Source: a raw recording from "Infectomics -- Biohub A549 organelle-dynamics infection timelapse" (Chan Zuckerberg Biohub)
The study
Live A549 human lung adenocarcinoma cells carrying fluorescent reporters were filmed on Mantis, a combined label-free and light-sheet microscope, in three wells: uninfected, dengue virus (MOI 5) and Zika virus (MOI 5), with 81 fields per well. The collection was made to follow cell organelles over time with and without infection.

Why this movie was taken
It is one of many fields of the uninfected control, which received no virus or vehicle; it was not chosen for what it shows and may be uneventful. Left panel: fluorescence, green = CAAX-mScarlet (plasma membrane), magenta = H2B-IFP (nucleus). Right panel: label-free phase of the same field, one plane. There are 11 frames, 120 min apart, from 5 h to 25 h after the other wells were infected (taking the archive's 'hours post perturbation' as the first frame); 0.260 µm per pixel. Fluorescence is a projection that may not span the cells' whole depth, shown with gamma 0.7 and fixed contrast; the brightest parts can saturate. Bleaching, drift and focus were not corrected. Fields of one well can overlap, so they are not independent replicates.

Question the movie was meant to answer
What do the membrane, nuclei and label-free appearance of uninfected cells do over these 20 h, as a reference for the infected wells?

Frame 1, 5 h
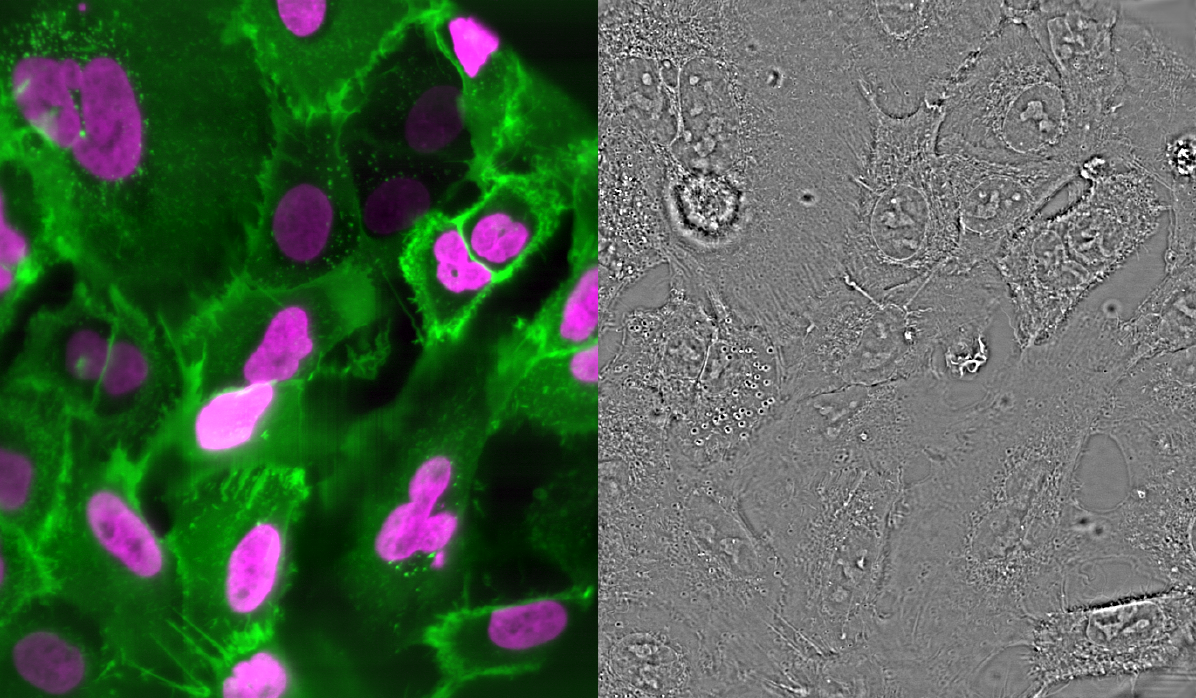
These are A549 cells, an epithelial line from a human lung adenocarcinoma, growing as a flat, adherent layer. The CAAX tail is lipid-modified and anchors mScarlet mainly to the inner face of the plasma membrane, so it traces edges, protrusions and contacts, plus some endomembrane. H2B-IFP is built into nucleosomes and reports chromatin. Normally such cells spread, crawl, exchange membrane with endosomes and divide about once a day. This well received no virus, so it asks how much of that change, including any spontaneous death, occurs without infection.

At 5 h most cells are well spread and in interphase: chromatin is diffuse, phase shows nucleoli, and no condensed mitotic figure is evident. Cell margins carry spikes and ruffles, and CAAX puncta beside several nuclei are probably endosomes or Golgi-related membrane. A compact pair with a bright membrane between their nuclei may be recent daughters, though the division was not seen. The population is already uneven. Reporter levels differ widely, some nuclei are paired, and one is multilobed with a small chromatin fragment beside it, probably from faulty mitosis, common in cancer lines. One cell holds many round vesicles or droplets, and a rough, rounded body lacking clear H2B signal is probably a dead cell or its remains. Such abnormalities therefore cannot by themselves indicate infection.

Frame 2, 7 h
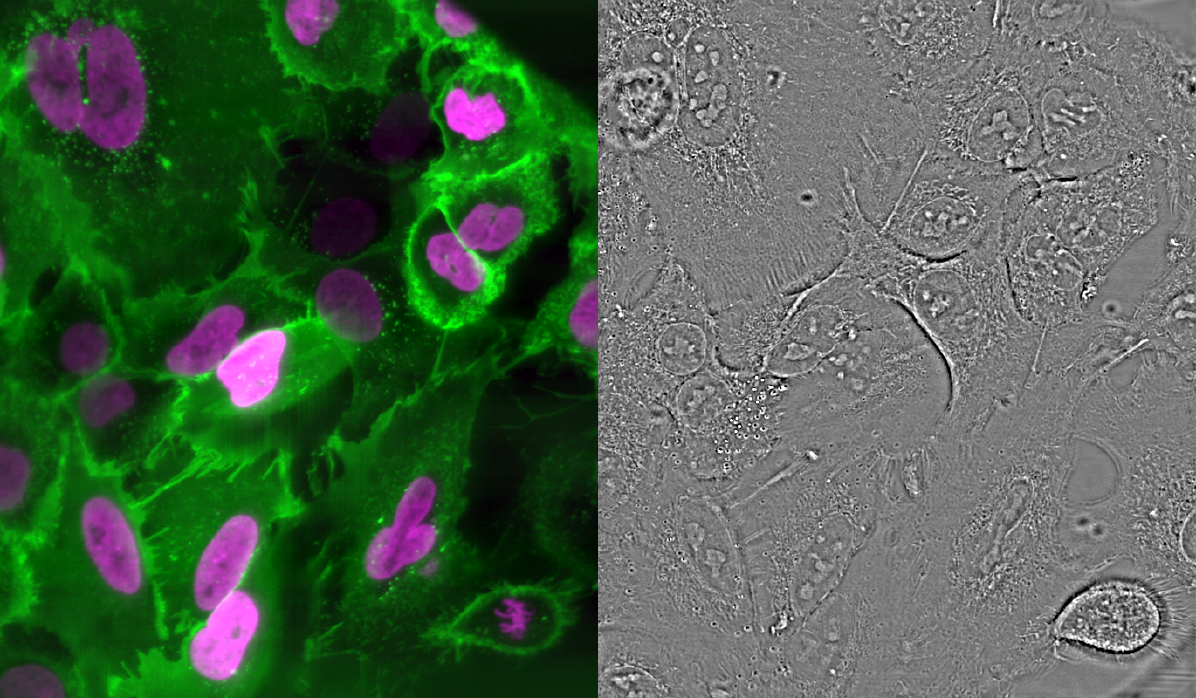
One cell near the lower right has entered mitosis. At 5 h its neighbourhood held a flat cell with a smooth interphase nucleus and nucleoli; now the cell is rounded, its nucleoli are gone and H2B marks a compact, ragged chromosome mass with projecting arms, suggesting prometaphase or early metaphase. Rounding normally comes from adhesion loss, cortical actomyosin tension and osmotic swelling, which make room for the spindle. CAAX outlines the rounded body, a tapered tail and fine peripheral fibres, probably retraction fibres still anchored to the substrate. Its modest H2B brightness may reflect chromosomes lying partly outside the projected depth.

The compact pair keeps its shared membrane and has a broader footprint, which is compatible with recent division without proving it. Its H2B is dimmer by about a third, but most nuclei in the layer fade to a similar degree while CAAX does not, so bleaching of the H2B reporter explains this better than any loosening of chromatin. Elsewhere interphase cells crawl and rearrange their contacts. The two adjacent nuclei near the droplet-filled cell have separated, and its droplets are more clustered. The multilobed nucleus persists. The rough body has shifted over the large paired nuclei, as a loosely attached dead cell would.

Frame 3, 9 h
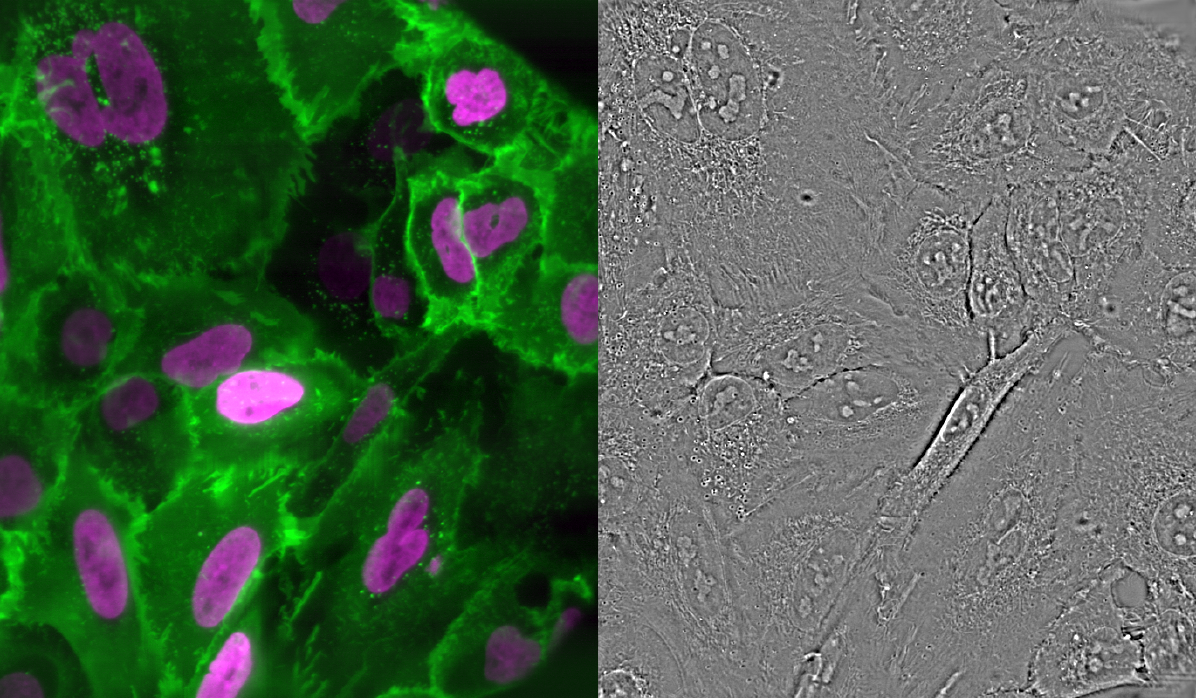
The mitotic cell has probably finished dividing. Where it stood rounded at 7 h, two flat neighbours now hold decondensed nuclei with nucleoli, one at the field edge, so anaphase, cytokinesis and respreading would all have fallen between frames.

A second division may also have gone unseen. The cell with the large, dim, round nucleus at the centre of the layer is no longer evident, and nearby are two smaller nuclei of similarly low H2B level: one in a compact cell beside the membrane-rich pair, the other in a thick, spindle-shaped cell. A thin strand seen in phase between them could be an intercellular bridge or just a cell process. Daughters commonly start with smaller nuclei and crawl apart, but migration of a neighbour into the gap would look similar.

The rough body has left the large paired nuclei, supporting a loosely attached dead cell, and CAAX puncta now cluster beside them, probably endosomal or Golgi-related membrane. The multilobed nucleus and its fragment persist without visible harm to that cell.

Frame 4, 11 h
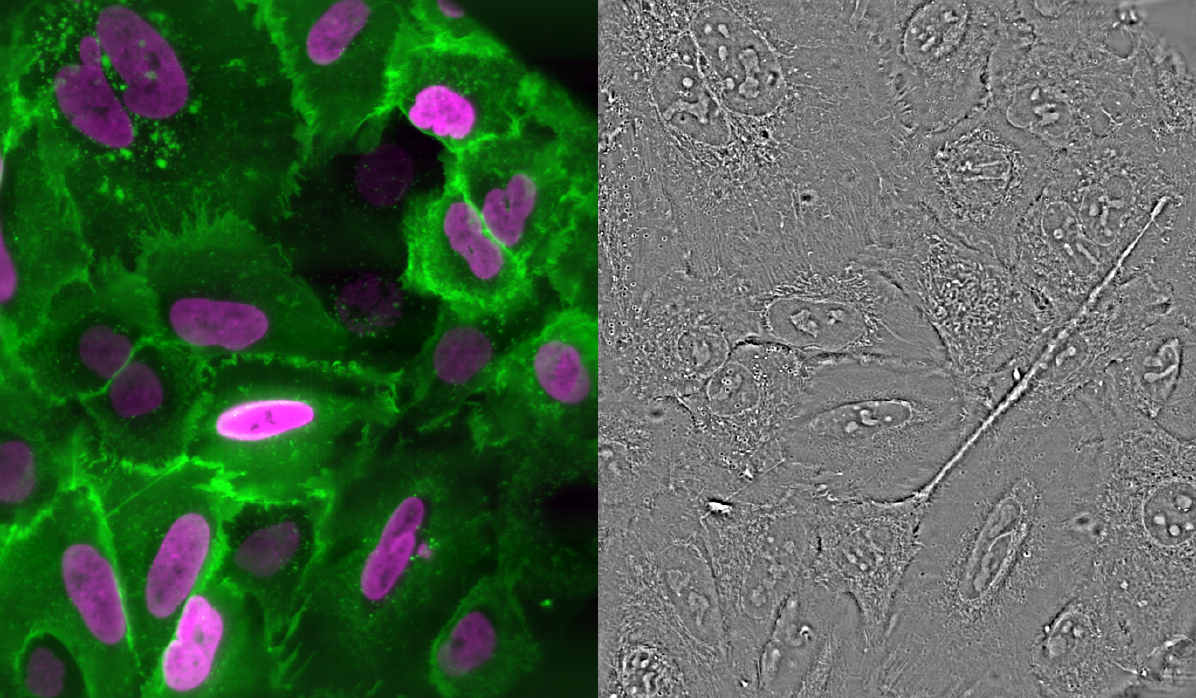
A cell in the middle of the layer now appears to be entering mitosis. At 9 h its very dim, round nucleus was smooth in H2B and held nucleoli in phase. Now its H2B is resolved into condensed threads with a ragged edge, and its phase interior is coarsely granular with no clear nucleoli, which fits late prophase or prometaphase. Condensin-driven chromosome compaction and nucleolar disassembly would produce this, and the cell has not yet rounded fully. The only other nucleus as dim, just above it, is still smooth and in interphase.

The two suspected daughters seem to have moved apart and flattened. Two larger, rounder nuclei of similar H2B level replace the small ones, one below the membrane-rich pair and one in a triangular cell farther down, supporting but not proving a division. The long, thin strand running from the triangular cell is probably the spindle cell's stretched trailing process; an intercellular bridge is less likely because it runs past the other nucleus.

One cell of the membrane-rich pair spreads a ruffled margin into the vacated space. The droplet-rich cell and its neighbour keep a CAAX-marked contact, and their nuclei have drawn together again on either side of it.

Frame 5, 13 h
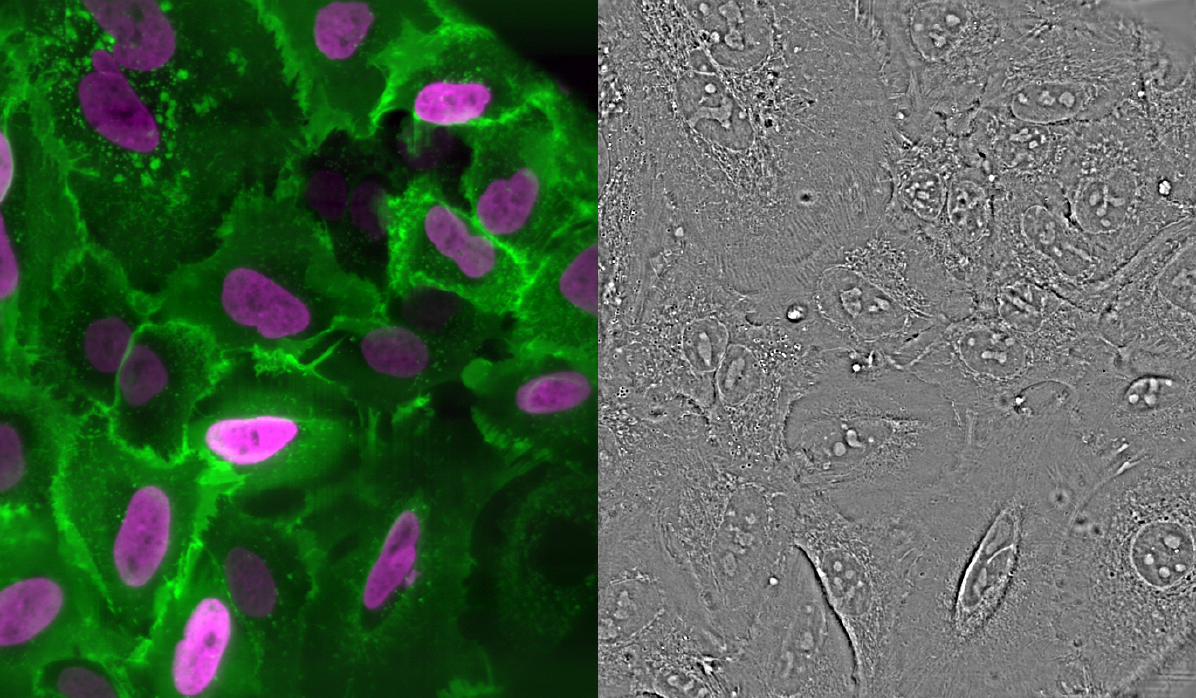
Two of the dimmest cells have probably divided since 11 h. Only two nuclei of this very low H2B level were present then, one in prophase and one still smooth just above it. Now there are four, all smaller than those two, with nucleoli visible in phase, and together they carry about as much H2B signal as the two did. Two lie side by side close to where the smooth nucleus had been; the others lie one above this pair and one below the membrane-rich cells, about 18 µm from the prophase site. The prophase cell has therefore probably finished mitosis, and the smooth one probably entered and left it unseen, since segregation and nuclear reassembly can fit within two hours. Which nuclei are sisters is unclear, and entry of one from the unlit corner of the field cannot be excluded.

The triangular cell has lost its long strand and become more elongated. This supports a trailing process that detached and retracted, although breakage is possible. The cell with the multilobed nucleus is now narrower and high-contrast in phase, probably contracting; its fragment persists. CAAX puncta beside the large paired nuclei look larger and more clustered, consistent with endosomal accumulation, here without virus.

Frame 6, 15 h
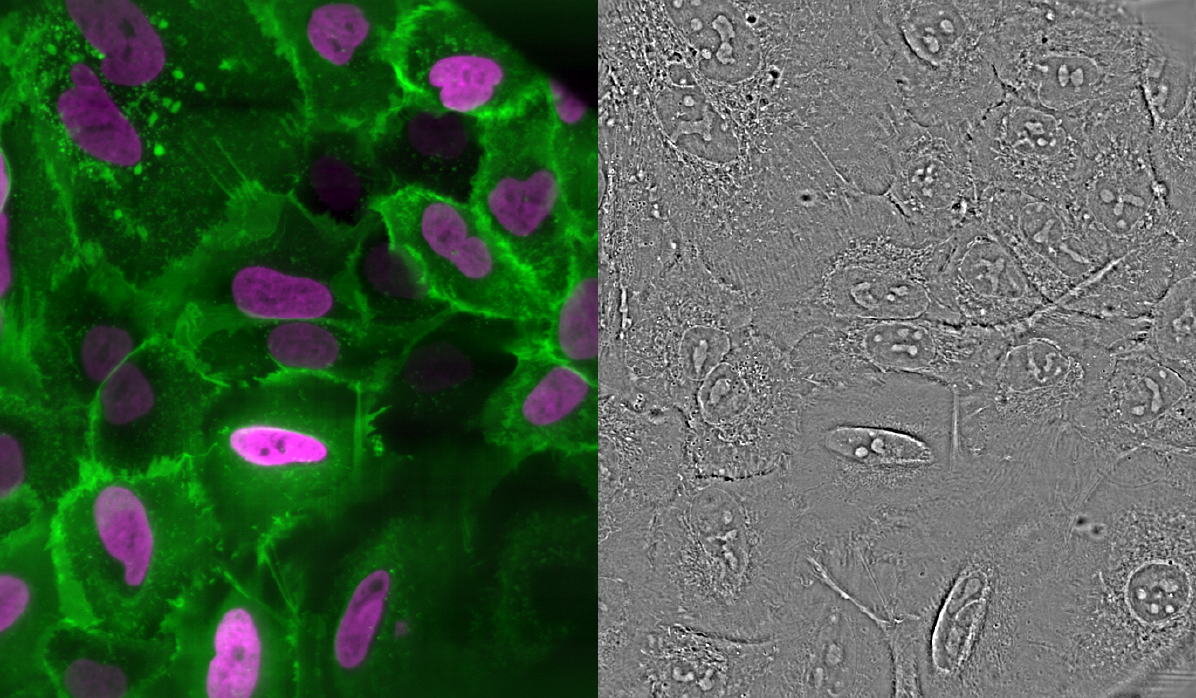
The layer is migrating and remodelling its contacts, with no mitotic figure evident. The four very dim nuclei have spread out. The two that lay side by side at 13 h are now apart, one almost in place and the other larger and shifted about 17 µm toward the membrane-rich pair, while the lowest has moved a similar distance away from that pair. All four have enlarged, which supports recent daughters flattening and separating but does not prove lineage.

The cell below the membrane-rich pair has probably crawled inward, as a matching nucleus now sits directly under the central one. A long, straight strand in phase runs back from it and may be its stretched rear. The triangular cell has gone, leaving a branched process that leads to the lower field edge, so it probably crawled out of view rather than died.

Several nuclei have changed shape: one has a tapered end, another a waist, others a notch. Actomyosin tension and crowding probably deform them. The multilobed nucleus's fragment now lies farther away, suggesting a detached micronucleus; its cell remains intact. CAAX puncta persist beside the large paired nuclei.

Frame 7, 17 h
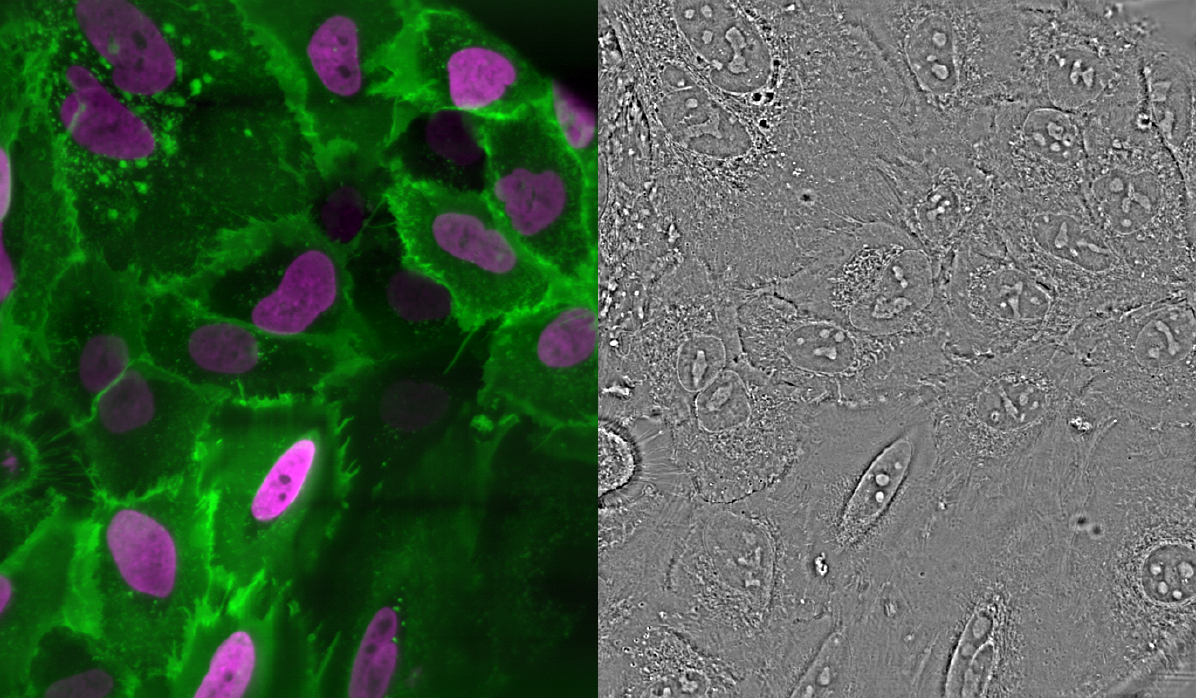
A cell at the left field edge has probably entered mitosis. A nearby edge nucleus was smooth at 15 h. Now a rounded, CAAX-outlined body stands there, its H2B confined to a small irregular mass that suggests condensed chromosomes, partly out of view or out of the projected depth. Fine CAAX-marked fibres radiate from it to its neighbours and substrate, as retraction fibres do when a cell rounds but keeps anchors that can guide respreading. Death is less likely because the margin is smooth and unblebbed.

Several nuclei distorted at 15 h have regained smooth ovals: the tapered one, the waisted one and a notched one, so those deformations were reversible, probably from transient cytoskeletal load. The central nucleus has instead bent around a cluster of vesicles, which may press on it.

The brightest-H2B cell has turned its nucleus, and the straight strand beside it and the branched process below are gone, probably retracted or detached. The cell with the multilobed nucleus is sliding toward the field edge, and its chromatin fragment, though faint, still travels beside the nucleus, as a micronucleus in the same cytoplasm would.

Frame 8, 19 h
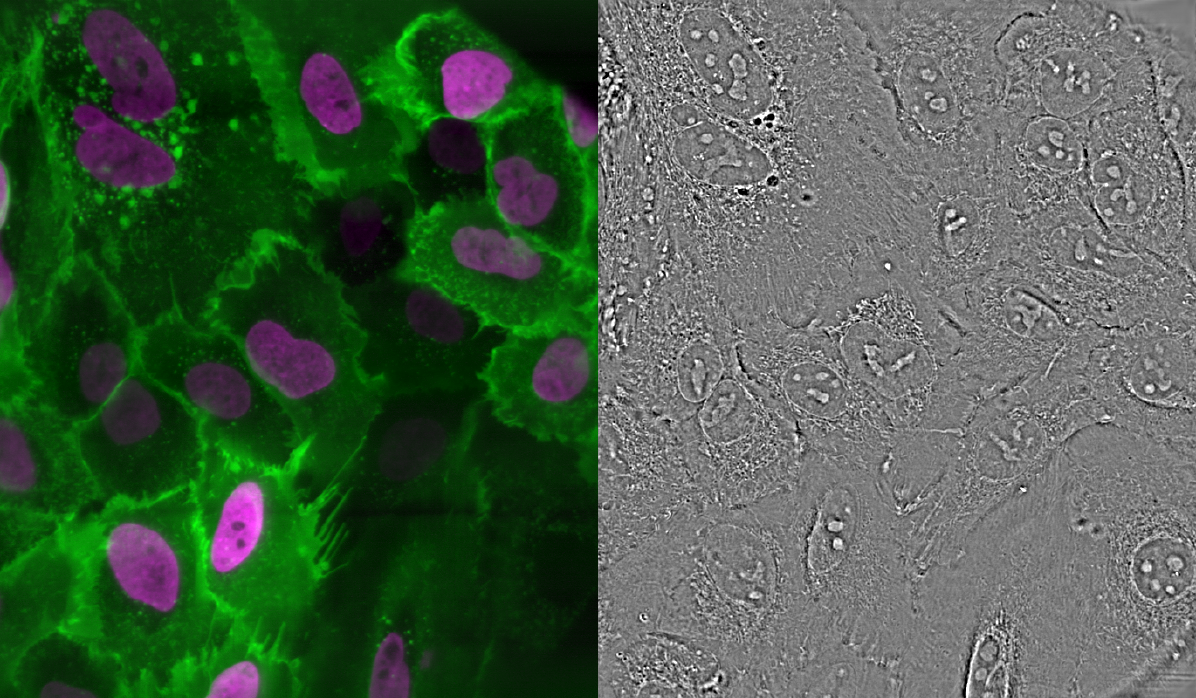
The cell rounded at the left edge at 17 h has probably exited mitosis. The rounded body and its radiating fibres are gone, and a smooth, decondensed nucleus lies at that edge in a flat cell. A sister, if present, would be out of view, and a neighbour could have moved in.

Elsewhere the layer is crawling and respreading. The brightest-H2B cell has moved down and left, and its nucleus has changed from a narrow spindle to a wider oval, probably because the cell flattened and its tension eased. Parallel CAAX-marked fibres on its opposite side are probably retraction fibres, still stuck to the substrate behind it.

The central cell pushes a ruffled margin upward, as actin-driven protrusion would. Its nucleus has turned, and the notch still faces the vesicle cluster, which supports local indentation by a perinuclear compartment. At lower right, a cell with little visible reporter now shows a broad, arced margin in phase, probably a spreading lamella. CAAX puncta beside the paired nuclei persist. No new death is evident.

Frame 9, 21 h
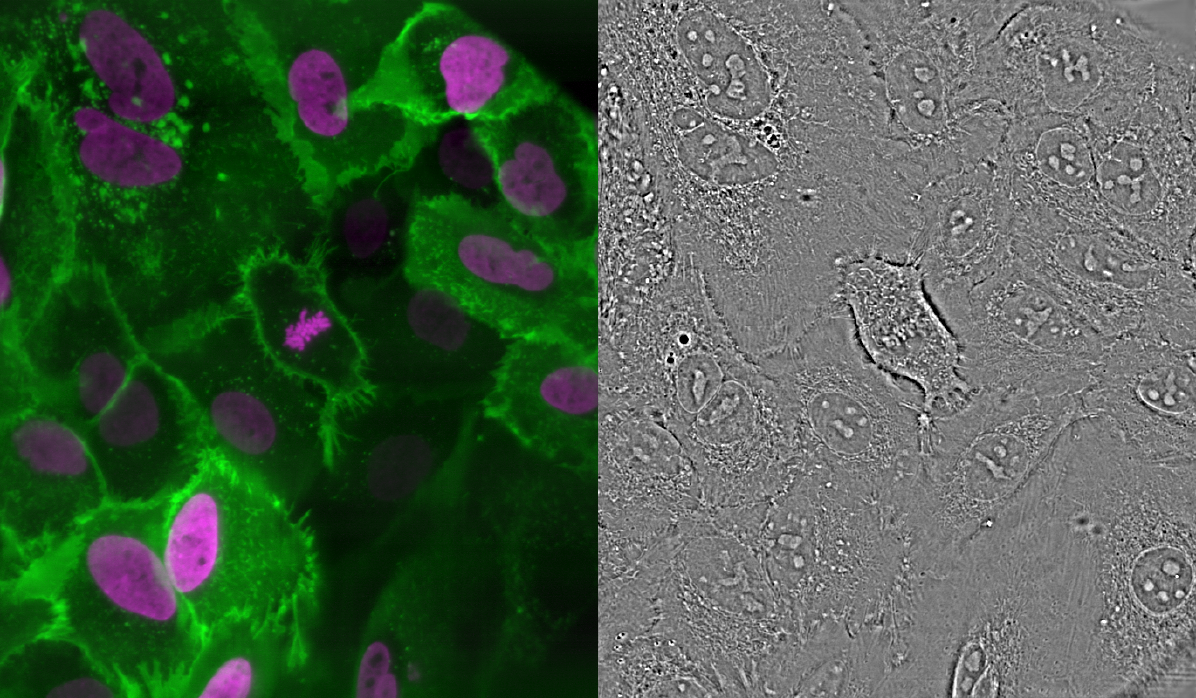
The central cell has entered mitosis, the clearest example so far. At 19 h its notched nucleus was smooth, with nucleoli in phase. Now its nucleoli are gone and H2B is packed into a bright, ragged band with separate chromosome arms, fitting late prometaphase or early metaphase with no segregation yet. The band lies roughly across the cell's long axis, so the spindle probably runs lengthwise, as cell shape often dictates.

The ruffled margin has been withdrawn and the body is narrower and high-contrast in phase but not yet round. Its CAAX outline bristles with short fibres and a frayed tail, probably retraction fibres preserving its anchorage. The earlier nuclear notch clearly did not prevent mitotic entry.

The brightest-H2B cell has continued leftward until its nucleus abuts its neighbour's, with CAAX signal between them, and its long trailing fibres are gone. A nucleus has also moved in from the left edge, possibly a daughter of the 17 h mitosis.

